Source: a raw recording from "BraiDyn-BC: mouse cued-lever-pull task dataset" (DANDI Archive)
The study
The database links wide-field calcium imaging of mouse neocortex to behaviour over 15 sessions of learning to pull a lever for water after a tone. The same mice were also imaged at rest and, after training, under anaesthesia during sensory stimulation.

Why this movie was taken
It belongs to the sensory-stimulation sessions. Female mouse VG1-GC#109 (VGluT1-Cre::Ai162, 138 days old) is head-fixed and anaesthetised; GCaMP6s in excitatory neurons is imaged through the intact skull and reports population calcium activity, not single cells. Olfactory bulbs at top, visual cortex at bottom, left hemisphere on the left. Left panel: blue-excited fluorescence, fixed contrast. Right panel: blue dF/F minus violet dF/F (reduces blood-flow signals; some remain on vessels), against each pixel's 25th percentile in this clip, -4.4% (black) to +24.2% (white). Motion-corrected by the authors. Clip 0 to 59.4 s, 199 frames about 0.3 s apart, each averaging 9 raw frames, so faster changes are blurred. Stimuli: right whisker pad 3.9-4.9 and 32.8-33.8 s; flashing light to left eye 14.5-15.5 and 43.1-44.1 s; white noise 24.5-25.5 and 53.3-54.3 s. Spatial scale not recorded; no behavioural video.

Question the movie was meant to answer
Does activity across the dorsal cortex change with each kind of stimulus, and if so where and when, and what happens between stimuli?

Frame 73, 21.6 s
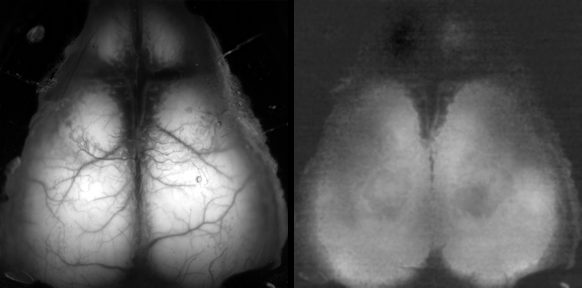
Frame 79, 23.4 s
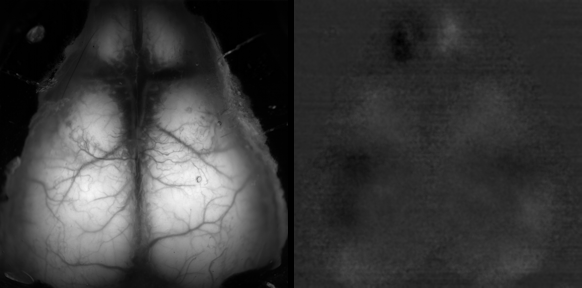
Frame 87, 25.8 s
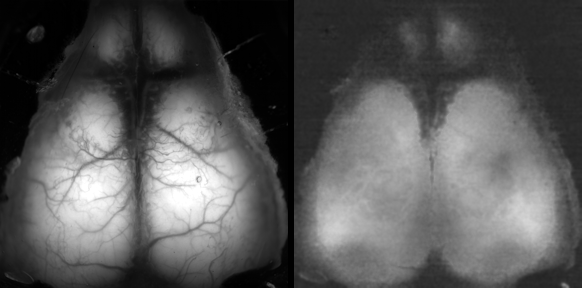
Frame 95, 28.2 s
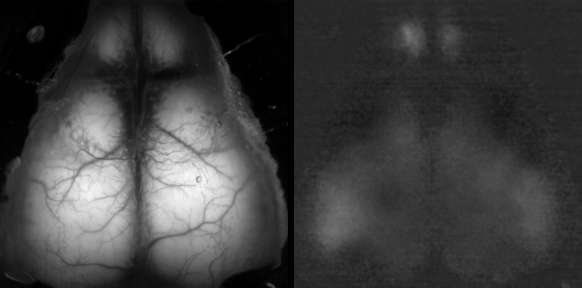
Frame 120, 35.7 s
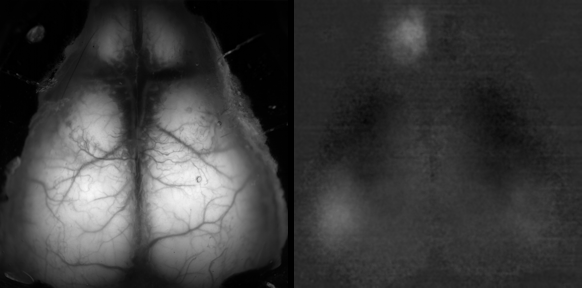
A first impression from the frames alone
Visual cortex stays active or re-lights during otherwise silent periods for seconds after each flash. Frames: after the first flash a right posterior patch outlasts the fading wave (15.0-16.5 s) and is still faint at 16.8 s. After the next spontaneous wave, paired posterior spots glow at 19.2-20.4 s while anterolateral cortex is below baseline. After the second flash, paired posterior patches, right stronger, remain at 47.1-47.4 s amid near-silence. In troughs away from flashes (11.7, 35.7, 42.3, 52.5 s) posterior cortex shows no such pair. Inference: the flash may leave visual circuits more excitable for several seconds, so that they persist or are recruited again through later waves. GCaMP6s decay alone is unlikely to last 4-6 s. Against this, posterior spots also remain weakly at 23.4 s, well after the flash.

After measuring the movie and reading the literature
Mouse visual cortex stays active after flicker ends
In three anaesthetised mice, visual cortex opposite the flashed eye stayed unusually active 1.5 to 3.5 seconds after flicker onset in 8 of 8 flashes, and visual cortex on the other side joined clearly in that window in 5 of 8, leaving bright patches when the rest of the cortex fell quiet.

Three tests that would settle the cause could not be run: electrodes in both visual cortices, other flash durations, and full 30 Hz data from whole sessions. What follows is what was seen in eight flashes, four movies and three mice.

The first reader's paired posterior patches are real after both flashes of the main movie. Troughs far from a flash show no mean excess, though single frames reach 2.3% in other movies. One left-only patch near 38.7 s had no flash.

The right-side effect repeats. At 1.5-3.5 s after onset, right visual cortex exceeds every flash-free window of its movie in 8 of 8 flashes, with three different references. The left is clearly raised in 5 of 8 and weak in 3, including the main movie's first flash, where it joined only around 4 s. Shifting flash times gives p=0.0003 for each side. Sixteen whisker and noise trials show nothing comparable on the right.

The meaning is narrower than proposed. The right excess rises clearly after the light ends in 7 of 8 flashes, which indicator decay cannot do. Decay-corrected drive lasts to about 3 s and averages near zero from 3.4 s. The patch seen in the next trough is therefore probably the indicator's decay from this late activity. Several results weaken a stronger reading. Late drive exceeds the first burst in only 3 of 8 flashes, so the late maximum is partly accumulation in a slow indicator. One flash barely rises after light-off. The late rise often coincides with a brain-wide wave. Whisker cortex also stays raised after 4 of 8 whisker trials, so the effect may not be special to vision.

The claim that circuits stay excitable through later waves rests on one flash of eight; at 6-9 s the mean is -0.4%.

Could processing have made it? The 0.3 s averaging blurs pulses and could blur onset by one frame, but not create seconds of activity. Per-pixel baselines and violet subtraction are not the source, since raw blue shows it too. The clips hold only eight usable flashes from 15-minute sessions, so counts are small and the left-side rate is uncertain. Wide-field light also mixes depths and neighbouring areas; 'visual cortex' is inferred from position and the contralateral flash response.

The source maps the first 2 s and reports right occipital activation. The nearest opened work, PMC4537103, describes a late V1 response in awake mice after brief flashes, not evident in field potentials beyond 200 ms. What remains new is activity after a 1 s flicker under anaesthesia, later, and often in both hemispheres: a new case of a known kind.

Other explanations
1. Many-second excitability re-lighting visual cortex in later waves (first reader). For: after 1 of 8 flashes (main, first) excess lasts to 24.3 s through two waves; decay constant to 20.4 s is 2.1-2.2 s against 0.97-1.5 s for other waves. Against: mean at 6-9 s is -0.4 on both sides. About 10% as a rule.
2. Indicator decay of the first response alone. For: late excess includes accumulation, and fading after 46.2 s (1.75 s) is only slightly slow. Against: clear rise after light-off in 7 of 8; the left starts late. About 3% for the whole effect, but probably most of the patch at 47-48 s.
3. Posterior spontaneous waves by chance. For: a left-only non-flash patch at 38.7 s. Against: 8 of 8, p=0.0003. About 3%.
4. Light-OFF response or flash-biased brain-wide wave. For: left drive and renewed right drive begin near 1.2-1.6 s, just after the light ends; waves often coincide. Against a pure OFF response: drive at 2.1-3.2 s is 1.0 or more in 7 of 8. Not separable with one stimulus duration; these would be forms of the main account.
5. Blood flow or light leak. Against: in raw blue, no consistent background step, outlasts the LED. Violet not available alone. About 2%.

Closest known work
PMC4537103 (Funayama 2015; opened in passages) is nearest. Same: an early, then a late slow V1 response (0.4-2 s) after a flash, including in voltage-dye imaging. Differs: awake mice, 17-50 ms grating flashes, right hemisphere imaged, and no evident long-delayed field potential for flashes over 200 ms. Left as new: activity outlasting a 1 s flicker under this anaesthetic, to about 3 s from onset, with the opposite visual cortex joining in 5 of 8.
PMC9722264 (opened in passages). Same: under slow-wave anaesthesia flashes evoke slow waves starting in visual cortex; about 2 s refractoriness. Differs: 10 ms flashes, one hemisphere; no late V1-restricted activity in the passages read.
PMC5429040, PMC11906431, PMC4988789, PMC7171107: openings only, not opened. Kuroki 2018 (same anaesthetic mixture, slow waves), cited by the source, was not read and could contain this.

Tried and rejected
Six-to-ten-second excitability: 1 of 8 flashes. My own stronger reading, that later bouts exceed the first: decay-corrected drive supports it in only 3 of 8, so dropped. A fixed three-pulse rhythm: not claimed at 0.3 s sampling. Pure decay: rejected. Reference choice: three references agree for the right side 8 of 8. Visual specificity: not established; left whisker cortex was raised 2.5-4.6 at 1.5-3.5 s in 4 of 8 whisker trials, and 0.4 to -2.1 in the other four. LED leak and saturation: rejected. Searches 34 and 35 were not run (limit).

